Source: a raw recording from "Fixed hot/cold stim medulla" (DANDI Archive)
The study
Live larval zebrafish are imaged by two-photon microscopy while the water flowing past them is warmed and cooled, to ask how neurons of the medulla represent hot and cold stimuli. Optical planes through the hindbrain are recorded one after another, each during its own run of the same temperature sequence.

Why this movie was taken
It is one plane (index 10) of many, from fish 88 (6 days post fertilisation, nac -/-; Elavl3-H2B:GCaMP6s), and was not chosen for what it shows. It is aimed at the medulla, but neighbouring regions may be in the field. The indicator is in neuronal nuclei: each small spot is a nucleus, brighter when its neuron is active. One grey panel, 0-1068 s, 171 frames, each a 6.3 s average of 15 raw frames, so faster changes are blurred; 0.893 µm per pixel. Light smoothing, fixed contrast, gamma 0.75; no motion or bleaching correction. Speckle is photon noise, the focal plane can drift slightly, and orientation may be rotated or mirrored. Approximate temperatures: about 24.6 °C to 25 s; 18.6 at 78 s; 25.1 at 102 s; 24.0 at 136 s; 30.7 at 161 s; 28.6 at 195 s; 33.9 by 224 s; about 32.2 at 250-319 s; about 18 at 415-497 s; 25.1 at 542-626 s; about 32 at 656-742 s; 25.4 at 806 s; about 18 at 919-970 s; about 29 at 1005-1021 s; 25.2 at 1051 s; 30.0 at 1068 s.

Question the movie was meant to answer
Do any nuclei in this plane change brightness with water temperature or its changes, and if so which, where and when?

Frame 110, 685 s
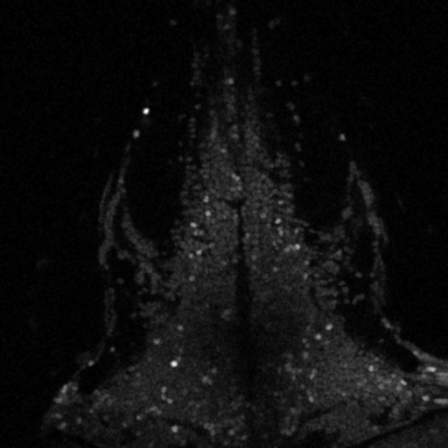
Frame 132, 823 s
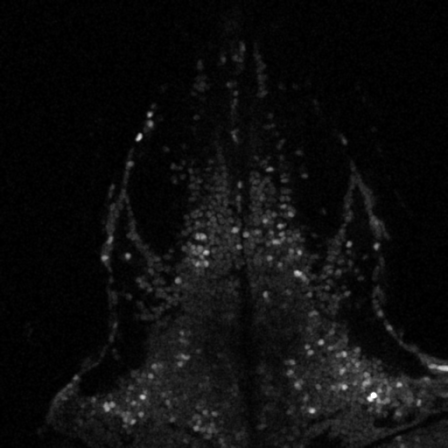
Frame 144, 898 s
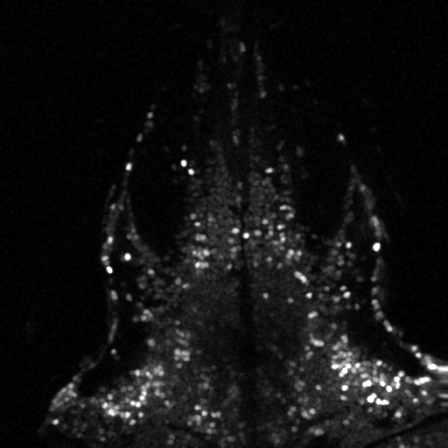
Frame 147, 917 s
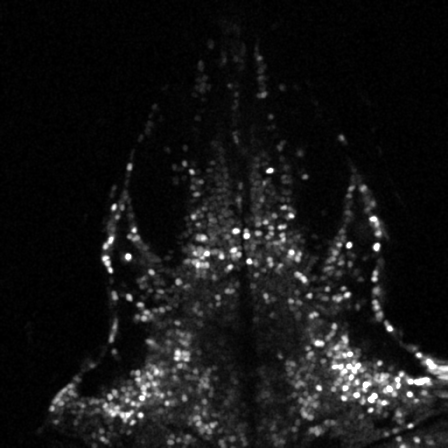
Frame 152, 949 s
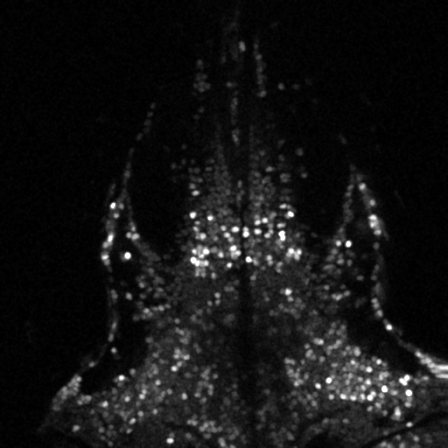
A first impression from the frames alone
Two cooling-responsive cell groups swap their order of recruitment when cooling starts from warm rather than neutral water. Seen: in cooling from about 32 °C, the flank pair is already among the brightest cells at 760 s while the neuropil-edge nuclei are not conspicuous; those are bright by 792 s. In cooling from about 25 °C, the edge nuclei lead: they are bright at 25 s and 880 s, when the flank pair is absent or faint, and the flank pair is strong by 57 s and 898 s. Inference: the order is not a fixed delay chain. The groups may have different temperature ranges, with the flank pair sensing falls from warmth and the edge nuclei a lower range, or be set by prior adaptation. The plane at 760 s is closer to the warm plane, so the edge nuclei may have been out of focus then.

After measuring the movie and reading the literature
Two cold-cell groups swap order by starting temperature
In one plane of one young zebrafish's hindbrain, six cells that respond to cooling switch on in one order when the water cools from about 32 °C (2 of 2 times) and in the reverse order when it cools from about 24 °C (2 of 2 times), and focus drift does not explain the swap.

What could not be tested comes first. There is no tail record, no third starting temperature, and only two repeats per condition; the pair of groups was found in 0 of 5 other movies, and a population-wide test was null in this plane. The claim is about six nuclei in one plane of one fish.

Two nuclei on one flank of the caudal mid-hindbrain, and two bilateral pairs at the edge of the neuropil-like zone, brighten when water cools. I registered each area separately and used tight windows, because my first, wide windows picked up neighbours. At half-rise the flank cell leads in 8 of 8 pairs in both ramps from 32 °C and in 0 of 8 in both ramps from about 24 °C. The 25% level agrees. At 75% the neutral ramps are mixed (4 of 8 and 2 of 8 flank-first), since edge cells rise there in two steps; so the swap is one of onset. The lead is 35 s in ramp 3 but only 4-11 s in ramp 2, one or two frames.

Could the imaging make this? Each frame averages 6.3 s, which blurs the ramp 2 lead but cannot create 35 s or reverse the sign. There is no projection. Clipping and display scaling affect peaks, not darkness. Focus moves with temperature, the first reader's fair worry. With responding cells masked, edge-dark frames at 754-785 s match edge-bright frames at 0.82-0.91, and flank-dark frames at 19-31 and 861-880 s match flank-active ones at 0.84-0.90; neighbouring frames give 0.91. Focus is not the cause.

The first reader's meaning is partly right. A fixed delay chain is excluded. A fixed warm range for the flank pair is not supported: it fades by 23 °C in ramp 2 while cooling continues, yet rises at 23-22 °C after neutral water. It behaves as if its window slides with recent temperature. The edge cells half-rise at 27.1-27.9 °C in both warm ramps, yet at once from 24 °C, as if gated by a ceiling or by recent warmth; one shared 32 °C start means these cannot be separated.

Against this account, the flank pair is silent in two smaller coolings from warmth, both groups are silent as water falls from 29 to 25 °C at 1021-1051 s, and the flank's required drop varies from 1.1 to 3.4 °C. Focus there is poor (0.76-0.83), so these do not refute it, but they lower my confidence in the mechanism.

The record reports nothing like this and no source paper was found. The nearest opened work, mouse lamina I neurons, already shows adapting cooling cells with thresholds near 27 °C and no response to cooling above skin temperature. What remains new is the second, sliding group and the reversal of order. The decisive test is volumetric imaging with equal-rate ramps from several holds, with tail tracking.

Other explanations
1. Focus drift. For: the plane moves with temperature. Against: responder-masked local matches of 0.82-0.91 in dark edge frames and 0.84-0.90 in dark flank frames, against 0.91 for neighbouring frames. About 5%.
2. Reader's fixed temperature ranges. Flank: rejected, since it is on at 23-19 °C after neutral water but fading by 23 °C in ramp 2. Edge: possible.
3. Purely relative detectors with fixed drop thresholds. Edge: rejected (about 5 °C from warm, under 0.5 °C from neutral). Flank: drop varies 1.1-3.4 °C, so only roughly fits.
4. Swimming or arousal event. For: all 4 edge cells on both sides rise within one 6.3 s frame in ramp 3. Against: near 27 °C in both warm ramps. No tail record; untestable here, 10-15%.
5. Different skin areas cooled at different times: fixed delays cannot reverse order. Low; local temperature not measured.
6. Chance between trials: same sign 2 of 2 per condition, but one lead is only 1-2 frames. About 5-10%.
7. History other than starting temperature (time on plate, order of ramps): warm ramps are the 2nd and 3rd, neutral the 1st and 4th, so simple drift with time does not fit; other history effects open.

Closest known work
Nearest: PMC8374708 (opened), mouse lamina I projection neurons. Same: cooling cells adapt to held cold, many have a threshold near 27 °C, baselines of 17-42 °C were compared, and cooling wholly above skin temperature gave no response, like the edge rule. Differs: mouse spinal cord, fast ramps, population result set by end temperature. Left as new: a second cell group whose window slides with starting temperature, and the reversal of onset order, in larval zebrafish hindbrain.
PMC10624821 (passages read): fly projection neurons with ON responses to change independent of absolute temperature, beside absolute-cold cells it cites. Same idea of parallel channels; differs in animal and in having no order comparison.
PMC4843090 (the search words gave no match, so not read beyond the abstract). PMC2683941 (abstract only): TRPM8 range differs between species; background.

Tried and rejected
- Population test (does ramp 3 minus ramp 1 onset predict ramp 2 minus ramp 4): rho 0.08 in this plane (116 cells, p=0.39), 0.12 plane 12 (60, p=0.37), 0.26 plane 5 (88, p=0.016), 0.30 plane 3 (65, p=0.014), 0.29 fish 89 (86, p=0.006), -0.09 fish 95 (82, p=0.40). Came out null in the main plane and two others, so no claim about two classes in the population.
- Template matching: no clean flank-type cell elsewhere; 3 weak plane 12 matches are active in warmth or start early.
- 75% rise: order not separated in ramp 1 (4 of 8) and weaker in ramp 4 (2 of 8 flank-first).
- Edge dips near 44 s and 892 s as flank rises: possible push-pull, not claimed.
- 1021-1051 s as a test of the 27 °C rule: no response, poor focus.
- The wide-window traces were contaminated by neighbours and replaced.

